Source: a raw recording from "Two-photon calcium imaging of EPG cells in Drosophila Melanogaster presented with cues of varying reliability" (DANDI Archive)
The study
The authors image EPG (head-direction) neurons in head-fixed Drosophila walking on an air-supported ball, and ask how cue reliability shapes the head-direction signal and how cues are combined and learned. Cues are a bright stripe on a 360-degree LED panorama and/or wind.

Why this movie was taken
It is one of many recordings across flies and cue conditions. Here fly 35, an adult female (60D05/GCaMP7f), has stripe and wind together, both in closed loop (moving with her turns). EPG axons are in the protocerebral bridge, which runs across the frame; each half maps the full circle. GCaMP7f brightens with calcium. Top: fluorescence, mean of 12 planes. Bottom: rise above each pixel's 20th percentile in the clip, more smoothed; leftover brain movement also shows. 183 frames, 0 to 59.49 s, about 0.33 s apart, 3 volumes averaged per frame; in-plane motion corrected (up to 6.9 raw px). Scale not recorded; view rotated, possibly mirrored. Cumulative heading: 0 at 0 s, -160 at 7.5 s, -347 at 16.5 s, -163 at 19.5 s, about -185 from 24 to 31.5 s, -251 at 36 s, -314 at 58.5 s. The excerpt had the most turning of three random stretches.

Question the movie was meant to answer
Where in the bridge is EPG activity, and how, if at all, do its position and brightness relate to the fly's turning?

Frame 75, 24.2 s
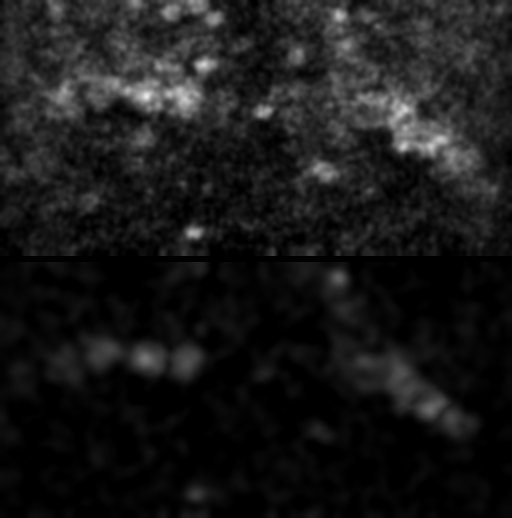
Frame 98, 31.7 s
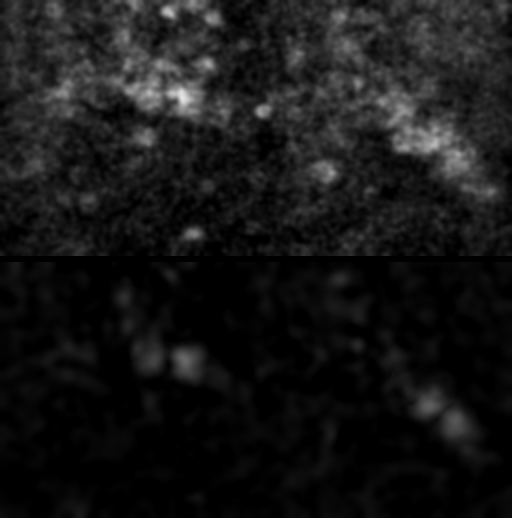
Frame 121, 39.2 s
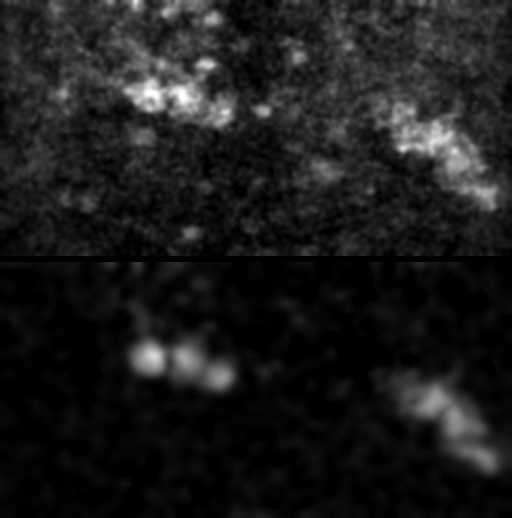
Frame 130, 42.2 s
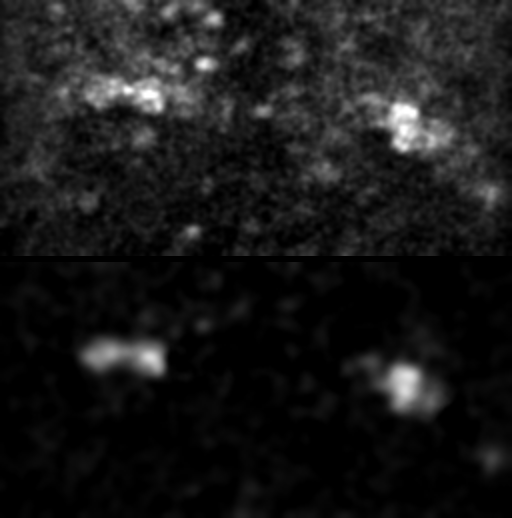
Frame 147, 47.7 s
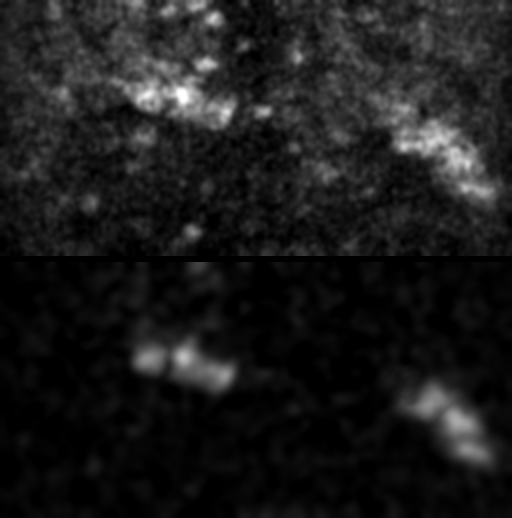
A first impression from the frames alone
Bump strength and position seem coupled: strengthening goes with a positive-direction shift, weakening with a negative slide. Seen: the bump brightens and steps in the positive-turn direction at 22.2-22.9 s, about 33 s and 41.2 s, with a smaller backward tip at 39.2 s and a slip just before the 47.1 s brightening. It dims and slides the negative way near 24, 36-37 and 43.5-45 s. The sampled heading barely changes in several of these (24, 33, 36-37, 44 s). Known: opposing PEN populations push the bump in opposite directions. Inference: a left-right imbalance in walking-dependent drive, or in recurrent weights, could shift the bump whenever overall gain changes, so gain changes would masquerade as turns. Unsampled turns are the main alternative. Advances without dimming, as at 47.7 s, show that the coupling is not absolute.

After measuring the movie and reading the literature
Fly compass signal shifts as it brightens
In one recording of one fly, the brain's compass signal slipped one way as it dimmed and moved back as it brightened in four of six listed moments, but the link did not hold reliably in her second recording or in three other flies.

What counts against it first: the coupling repeats in 0 of 5 other movies, 1 of 6 named events fails and 1 is weak, and the decisive tests (PEN activity, darkness, continuous yaw) cannot be run here.

EPG neurons carry the fly's heading as a bump of activity, repeated in each half of the protocerebral bridge. The first reader thought that in this fly the bump moves in the positive-turn direction when it brightens and the negative way when it dims. I traced it in every frame. Its two copies move together and follow heading (r 0.88 at 0.4 s lag).

Four of six named events are clear. Near 24 s, as the fly stops, the bump fades to about two thirds and slides by 57 degrees while sampled heading changes by 8. Near 33 s, as she starts again, it almost doubles and jumps 41 degrees forward while heading changes by -7. The other two clear ones are at 22 and 36-37 s. The step at 41 s goes with a real turn and no brightening, and large brightenings at 39 and 47 s shift the bump by only +9 and -9 degrees. Within frames 64-150 the correlation is 0.45-0.51 (p 0.018); at 50-59 s it is about zero.

It is not general. The same fly's second recording has the opposite raw sign; three other flies show none. Offset between bump and heading follows bump strength in 24 of 24 analysis variants here, mostly through one stop, but in 18 of 24 in her second movie and inconsistently elsewhere.

The best account (about 40%) joins two things. Amplitude rises with turning speed, published (PMC5440168, PMC9729112) and positive in 6 of 6 movies by mean amplitude. And after a fast turn the bump here was misplaced, stayed so while the fly stood, and returned once she moved. That cues did the correcting is inferred; error shrinks with amplitude in only 2 of 6 movies. A left-right imbalance remains possible (about 10%) and untested: left-right EPG asymmetry predicts nothing, but the measure also misses true turns.

The data handling could contribute. Heading is sampled every 1.5 s, frames average 3 volumes and 12 planes, and the clip was chosen for turning. Simulated dimming over residual background biases phase by up to 26 degrees, so part of the slide may be estimation bias. Image motion of at most 0.4 px is too small.

The nearest opened paper, PMC9729112, has movement-linked amplitude and no offset rotation after dopamine activation. In the passages read, the source paper does not report this coupling. One episode in one fly is a lead, not a finding.

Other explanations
1. Fly-specific left-right PEN or weight imbalance scaled by gain (reader's reading), about 10%. For: same-sign offset-amplitude relation in both fly-35 recordings with the bump resting at different bridge positions. Against: second movie fragile; absent at 50-59 s; two large brightenings without shift; left-right EPG asymmetry does not predict residual bump movement in 6 of 6 movies (|r| at most 0.14), a weak test because EPG are not PEN and it also failed to detect true turns (|r| at most 0.16).
2. Unsampled turns, lag or imperfect heading gain, about 20%. For: 1.5 s sampling; the 41 s step has a real turn; slopes 0.69-0.94 in the two-cue and fly-35 movies other than 0.58 in fly 33. Against: at 31.5-33 and 22.5-25.5 s sampled end points barely differ while bump end points do.
3. Phase-estimation bias (dim bump over residual pattern, uneven labelling, one-sided broadening), about 20%. For: simulated bias to -26 deg; fixed flank at 33 s. Against: 24 of 24 pipelines keep the offset relation, including thresholded ones; peak visibly relocates.
4. Brain motion or focus, under 5%: at most 0.4 px, versus shifts of tens of px. Its 0.71 correlation with phase is expected if the moving bump itself drives registration, but that was not separated. Focus cannot be checked in a plane-averaged movie.

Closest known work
Nearest opened: PMC9729112 (passages): EPG amplitude correlates with rotational speed; ExR2 dopamine follows turning, and its activation raises amplitude without rotating the overall offset. Same: movement-dependent amplitude. Left as new: only the possible signed link between offset and amplitude in one fly; the ExR2 null mildly argues against a general one.
PMC5440168 (opened, passages): EPG amplitude rises with angular velocity; P-EN and EPG differ left-right in the bridge during turns. Same: amplitude follows movement. Differs: no offset tied to amplitude in the passages read.
PMC9286743 (opened, passages; model): weight asymmetry gives drift and animal-specific side bias. Same: individual signed bias. Differs: not tied to gain changes in the passages read.
PMC12321575 (source, opened, passages): amplitude and offset treated separately.
PMC5529380 (search summary only): model of coupled symmetric and asymmetric rings.

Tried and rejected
General coupling across flies: rejected. Coupling through the whole movie: about zero at 50-59 s. Amplitude as a fixed function of position: in-window r only 0.14. Image motion: too small. Event counts by automatic detection: too few (5 brightenings: 3 positive, 2 negative). Offset-amplitude link in the second movie: pipeline-dependent. Cue correction as a general rule: 2 of 6 movies. Left-right asymmetry against residual bump velocity: null in 6 of 6, but insensitive. Fly 33's wind-only movie has too weak a bump in its dim spells for reliable phase. Not excluded as a source: averaging (12 planes, 3 volumes) blurs fast turns and hides depth changes, and the clip was picked for most turning, so stop-and-go episodes are over-represented.

